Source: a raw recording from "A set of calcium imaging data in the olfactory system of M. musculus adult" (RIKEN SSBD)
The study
In vivo two-photon GCaMP imaging of the adult mouse olfactory system, from sensory neurons to mitral/tufted cells, comparing activity during nasal airflow (natural breathing, artificial sniffing or continuous flow) and during odors at several dilutions.

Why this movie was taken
It is one of a series of short scans of the dorsal olfactory bulb in an anesthetized mouse, recording ongoing activity with no odor listed. GCaMP3 reports calcium in mitral/tufted cell dendrites in glomeruli. Both panels show the same 509 x 56 µm strip, 0.66 µm per pixel (enlarged 3x). Top: gray fluorescence, fixed contrast, lightly smoothed. Bottom: dF/F against the whole-movie mean, 5 µm blur: black no change, red +12%, yellow +32%, white +60% or more, blue -10%, cyan -20%. There are 120 frames, 0.061 s apart, 0.0 to 7.3 s from the recording's start. Sniff times, breathing mode and any stimulus are unknown. Blue means below the movie's own mean, not necessarily inhibition. Motion and bleaching are uncorrected and detector offset is not subtracted, so drift can look like signal. No glomerulus is labeled. Nobody chose this recording for what it shows; it may be uneventful.

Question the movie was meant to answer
Without a listed odor, does calcium signal in mitral/tufted dendrites change over time, and if so where and with what timing?

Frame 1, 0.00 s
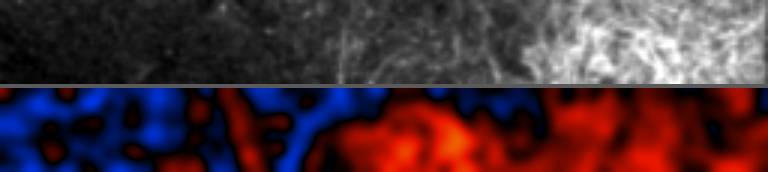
The strip crosses the glomerular layer of the dorsal olfactory bulb, where mitral and tufted cells send apical dendrites into glomeruli and branch into dense tufts. Each glomerulus collects axons from sensory neurons sharing one odorant receptor. Their glutamate depolarizes the tufts, calcium enters through voltage-gated channels and NMDA receptors, and GCaMP3 brightens, while periglomerular and short-axon cells restrain the response. From other work, sensory neurons also respond to airflow itself, so breathing can drive rhythmic glomerular activity without odor; recurrent excitation among tufts can also produce slower bursts. The movie asks whether such ongoing activity appears here.

At the start, a tangle of strongly labeled dendrites fills one end of the strip, about 160 µm across, probably one or two glomeruli. Beside it, dimmer fibers curve around what may be a second glomerulus, and the far end holds little labeled dendrite. Calcium is already above the movie average in both dendrite-rich areas, modestly in the bright tuft and highest, roughly 20%, in the core of the dim one. That suggests the recording opens during or just after activity, although early bleaching or a focus shift could also raise the first frame. The patchy departures in the sparse end are probably mostly noise.

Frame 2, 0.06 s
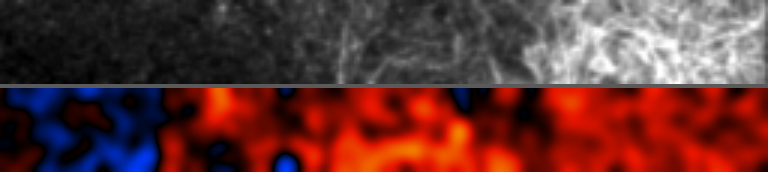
Calcium stays above average in both dendrite-rich areas, and the largest change is in the sparser tissue beside the dim dendritic area, on the far side of its curved fibers. That tissue climbs from about its mean to roughly 9% above it in one frame, while the dim core edges from about 12 to 14%, with its brightest parts near 20%, and the densely labeled tuft from about 6 to 8%. If this is calcium, mitral/tufted dendrites across these areas are probably being depolarized together, by sensory input or by excitation shared among tufts. The far sparse end remains slightly below its mean, so a uniform brightness change across the strip does not explain the pattern.

A single 0.06 s step is weak evidence, however. It is about as fast as GCaMP3 can rise (44-60 ms in heart muscle cells, PMC4630588), the dim tissue is noisy, and a small brain movement could brighten the same fibers. Whether the elevation decays smoothly should help separate activity from noise, though slow motion could still mimic it.

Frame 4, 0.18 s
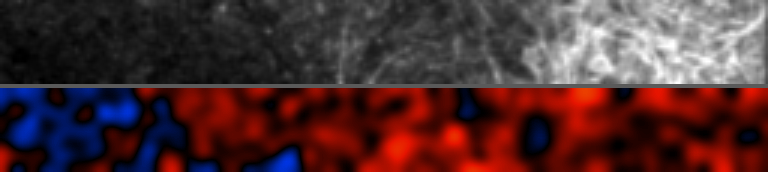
Calcium is probably starting to fall in all three labeled areas together. Over 0.12 s the dim core drops from about 14 to 8% above its mean, the sparser tissue beside it from about 9 to 4%, and the densely labeled tuft from about 8 to 5%. If this is activity, depolarization has weakened and pumps and exchangers are clearing calcium faster than it enters. The dense tuft loses a similar fraction of its elevation as its neighbors, so these frames do not show different time courses in the two dendrite-rich areas; a shared input that has just ended would fit.

The speed is compatible with GCaMP3, whose signal decays with a time of about 0.22-0.25 s in heart muscle cells (PMC4630588) and would lose roughly 40% in this interval. Noise or a slight focus shift may still contribute. The sparse end only reshuffles its patches around a low level, with no sign of organized activity.

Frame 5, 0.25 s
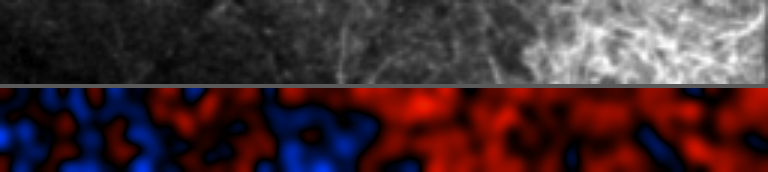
Calcium continues to subside, with the remaining elevation in the dim core and the dense tuft. The core is now about 5% above its mean and the dense tuft about 4%, while the sparser tissue beyond the curved fibers has reached its mean or slightly below. That tissue has lost about 10% in three frames, from a peak of about 9%, whereas the core started higher and has not yet come down as far. If this is calcium, the depolarization that raised these areas has ended and clearance is under way.

The loss in the sparser tissue is brisk for GCaMP3 but spread over almost 0.2 s, so indicator decay can account for much of it; photon noise or motion may add to it. The straight fiber within the darkened tissue stays visible, which argues against a large focus shift but does not exclude a small one. Inside the core, the strongest patches change place without a coherent path, so they do not indicate activity spreading between dendrites.

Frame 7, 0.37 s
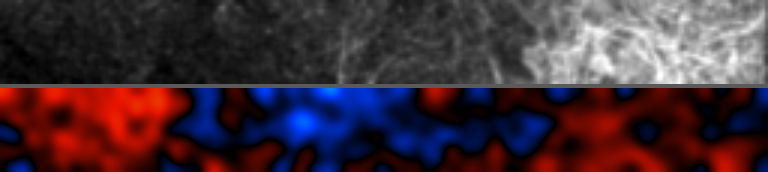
Calcium is probably rising in the sparsely labeled end while it finishes falling in the dim dendritic area. In the sparse end, scattered patches merge within two frames into an elevation about 120 µm across, averaging about 6% above its mean with patches near 13%. That is the size of a large glomerulus (median diameter near 78 µm, PMC12686850), and a rise over about 0.1 s suits GCaMP3, so weakly labeled tufts there may be receiving input of their own. My earlier reading of this end as mostly noise may therefore need revising.

The dim core is now slightly below its mean. The tissue around the straight fiber bottomed at about 6% below its mean one frame ago, and the dense tuft at about 2% above; both have just begun to turn upward. Opposite changes in separate areas rule out uniform drift and fit glomeruli active at different times, but brain tilt could also raise one area and lower another. The sparse end shows no newly distinct fibers, and its baseline is so dim that small amounts of out-of-focus light matter. Persistence over the next frames would favor calcium.

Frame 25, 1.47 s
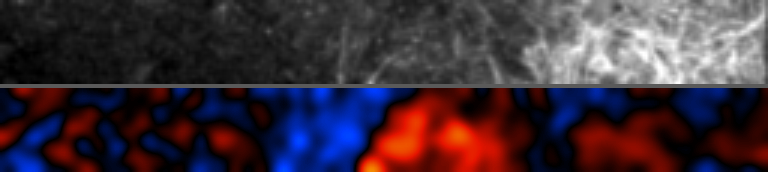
Mitral/tufted tufts in the dim dendritic area have probably fired a strong burst, beside a neighbor that pulses rhythmically. The dim core dips to about 7% below its mean at 0.49 s, recovers to about 6% above it by 0.67-0.80 s, then climbs from about 5% to 23% between 1.04 and 1.16 s, with patches near 30%. It is back to about 11% at 1.47 s. This rise and slower fall suit calcium entry followed by clearance, and the active region, roughly 100 µm wide with an edge along the curved fibers, suits one glomerulus whose tufts share input and excite one another.

The margin beyond that edge pulses at 0.49, 0.86 and 1.23 s, from about 6-8% below its mean to 7-8% above. The interval of 0.37 s, or 2.7 Hz, lies within the 2-4 Hz breathing range of anesthetized rodents (PMC7378796), so breath-driven sensory input is likely, although breathing movement could give the same timing. The core's low point at 0.49 s and its burst onset near 1.10 s are out of step with the margin, so movement shared by both cannot easily explain them. The dense tuft ripples with the margin.

The sparse end stays raised until about 0.6 s and then fades, a time course also compatible with calcium. It is not renewed with the following pulses.

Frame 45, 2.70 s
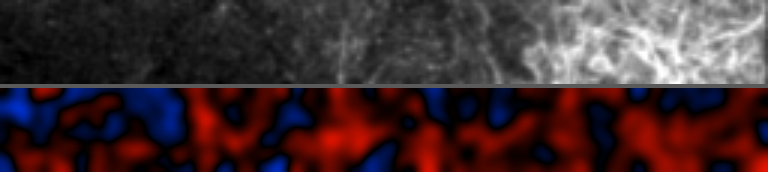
The burst in the dim glomerulus has mostly been cleared, and its decay is broken by small pulses in step with the neighboring margin. Its core reaches about 12% above its mean at 1.66 and 1.96 s, 11% at 2.33 s and only 4% at 2.70 s, with successively lower dips between. At matching low points of the margin, the core stood at 11% at 1.47 s and 1% at 2.57 s. Pumps and exchangers are probably removing the burst's calcium while each breath adds a little more.

The margin keeps its 0.37 s rhythm. It rises over about 0.17 s and falls over about 0.20 s, a modest swing that GCaMP3 can follow. The straight fiber and the fine mesh around it brighten and dim together inside a territory with a sharp edge along the curved fibers. The pattern of fibers stays nearly the same between high and low phases, with no detectable sideways shift large enough to explain the change. This fits breath-locked calcium in tufts of a separate glomerulus better than tissue moving in and out of focus. Other work finds bulb activity locked to breathing without odor (PMC3610170, PMC7378796). A small depth movement is not excluded, and airflow was not recorded here. The dense tuft carries a weaker version of the rhythm.

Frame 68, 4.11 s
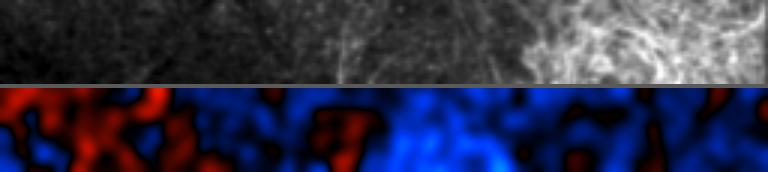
Calcium in the dim glomerulus has fallen to a low level, while the margin beside it keeps pulsing and the sparse end has a second rise of its own. After a small pulse to about 4% above its mean at 3.43 s, the core drops and stays 6-10% below from 3.74 to 4.11 s. The low region has the same edge along the curved fibers as the earlier burst, as expected if one glomerulus has lost excitation. This could simply be rest between bursts, since the burst raises the movie mean; periglomerular inhibition is possible but not shown.

The margin pulses at 3.06, 3.43 and 3.80 s. From 3.80 to 4.05 s it falls from about 8% above its mean to 6% below, while the adjoining core changes by only about 3%. A movement strong enough to drive the margin would have to leave its immediate neighbor almost untouched, so breath-locked calcium in a separate glomerulus is the better reading.

The sparse end is raised about 4-7% from 3.80 to 4.05 s, over about the same 120 µm as at 0.37-0.55 s. It stays up through the margin's fall and was absent during the eight intervening margin pulses, so it does not follow breathing movement. Weakly labeled tufts there may have their own slow, occasional activity, though the area is so dim that out-of-focus signal could contribute.

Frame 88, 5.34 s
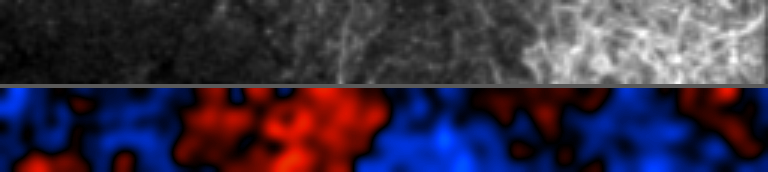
A single thin dendrite on the sparse side of the straight fiber has brightened strongly, while the dim core has shown a weak rise and fall. The process first brightens by about 25-30% near 4.54-4.66 s, partly fades, then climbs from 4.90 s to about 45% above its earlier level by 5.34 s. It brightens along at least 40 µm while tissue a few micrometers away hardly changes. That suits calcium entering one mitral or tufted dendrite, perhaps during a burst in that cell alone, since activity of a whole glomerulus would raise its neighbors too. The process was faintly visible before, so a small local depth shift bringing it into focus remains possible.

The dim core rises from about 9% below its mean at 4.41 s to near or slightly above it at 4.66 and 4.97 s, with a dip between, then falls to about 8% below by 5.34 s. The margin is raised at both 4.97 and 5.34 s, so the core's fall is not set by the breathing phase. This may be a small burst, or only a return toward the mean.

The margin keeps pulsing about every 0.37 s, including 4.60, 4.97 and 5.34 s. Its high level beside a low core at 5.34 s supports two glomeruli with different activity.

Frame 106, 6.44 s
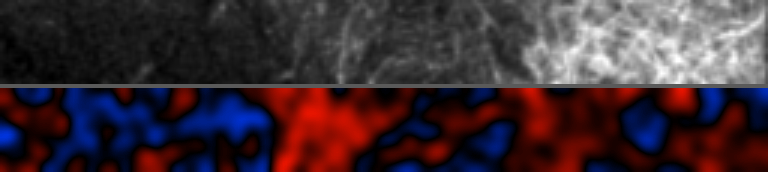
One thin dendrite on the sparse side of the straight fiber stays bright, probably because that cell is still active, while the dim glomerulus makes small rises without a clear new burst. The process holds at roughly 30-50% above its earlier level for the whole interval, about 1.1 s, while the tissue around the straight fiber continues to rise and fall. A level held for three breaths suits sustained or repeated calcium entry in one mitral or tufted cell; a local focus change could also hold it bright.

The dim core falls to about 11% below its mean at 5.52 s, recovers to near it by 5.76-6.07 s, drops to 7% below at 6.25 s and returns by 6.44 s. These returns only reach the mean, so they are weak evidence for bursts. The last fall and recovery runs in step with the margin and dense tuft, as expected if breath-driven input reaches all of them, or if a small movement adds to each.

The margin keeps its rhythm, with pulses at 5.70, 6.07 and 6.44 s. The sparse end rises weakly from about 5.8 to 6.2 s, reaching about 4% near 6.01 s, without following the margin cycle by cycle.

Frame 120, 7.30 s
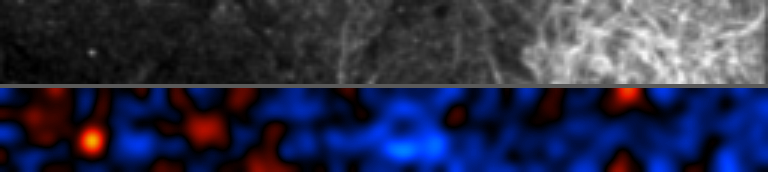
Mitral/tufted tufts in the dim glomerulus have returned to a low-calcium state, probably because their excitation has weakened. Their core, near its mean at 6.44 s, holds about 8-10% below it from 6.80 to 7.17 s and ends about 7% below. Between 6.87 and 7.17 s the margin falls from about 5% above its mean to 6% below and rises again to 6% above, yet the core barely moves. The breathing rhythm is therefore strong in one territory and nearly absent in its low-calcium neighbor at this time.

The bright thin dendrite finally loses its signal, from about 40% above its earlier level at 6.87 s to 20% at 6.99 s and 7% at 7.30 s. An end to that cell's burst followed by clearance would produce this; a focus change would have to have reversed. The sparse end is again slightly raised, about 3-4%, at 6.87-6.99 s. A pinpoint flash there appears only in the last frame, so it is probably noise.

Overall, the movie best supports two kinds of ongoing activity in neighboring glomeruli: a regular breathing-rate rhythm in the margin and slower, irregular calcium changes in the dim core, strongest near 1.2 s. It does not record breathing, so the link to airflow is inferred.

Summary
Each glomerulus pools axons from sensory neurons carrying one odorant receptor. Their glutamate excites mitral/tufted tufts, which also excite one another, while local interneurons restrain them; GCaMP3 reports the resulting calcium. Neighboring territories in this strip behave differently. The margin around the straight fiber, probably part of one glomerulus, pulses every 0.37 s (2.7 Hz) for the whole movie, about 20 times, swinging roughly 10-17% from trough to peak. The dim core beside it, about 100 µm wide and probably another glomerulus, changes slowly and irregularly. It falls from about 12% above its mean at 0.00 s to 7% below at 0.49 s, bursts to about 23% at 1.16-1.23 s, decays in steps until about 2.5 s, and is lowest near 3.7-4.4, 5.3-5.5 and 6.8-7.2 s. The densely labeled tuft carries a weaker version of the rhythm on a slow decline. The sparse end rises about 6% at 0.37-0.55 and 3.80-4.05 s, and more weakly near 6.0 and 6.9 s. One thin dendrite brightens in steps from about 4.5 s, holds about 40% above its earlier level until 6.9 s, then fades.

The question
Yes, signal changes without a listed odor, with two kinds of timing. The margin's rhythm lies in the 2-4 Hz breathing range of anesthetized rodents (PMC7378796), and odorless breathing-locked bulb activity is known (PMC3610170). Calcium is the better reading than movement: the rhythm stops at a sharp edge along the curved fibers, the fiber pattern is preserved as it brightens, sideways shifts are too small, and the core can stay low and nearly flat while the margin swings. Its rise of about 0.17 s and fall of about 0.20 s are within GCaMP3's reach. Small depth movement could still contribute, especially to the dense tuft's ripple. The core's slow burst fits calcium entry and clearance in one glomerulus; its later returns reach only about the mean and are weaker evidence. Bleaching or drift could contribute to the slow decline. Breathing was not recorded, so sniff phase and cause remain unproven.

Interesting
1. Adjoining glomeruli differ: the margin follows nearly every cycle, whereas the core ripples clearly while its burst decays but hardly at all in its low states at 3.8-4.4 and 6.8-7.1 s. Airflow sensitivity may differ with receptor type, or the core's response may depend on its excitability. Confidence is moderate that they differ, low on why. Recording respiration and plugging the nostril, with a calcium-insensitive reference dye, would test it.

2. A single dendrite stays bright for about 2 s while its surroundings change little. A long burst in one mitral or tufted cell could do this; local focus change is the alternative. Confidence is low to moderate. Fast volumetric imaging, or recording from the cell, would decide.

3. The sparse end's two clearest rises, about 120 µm wide and 0.3 s long, skip eight intervening breaths. A weakly labeled glomerulus may be active independently of breathing, or out-of-focus tissue may contribute. Confidence is low because the baseline is so dim. Longer recordings at several depths would help.

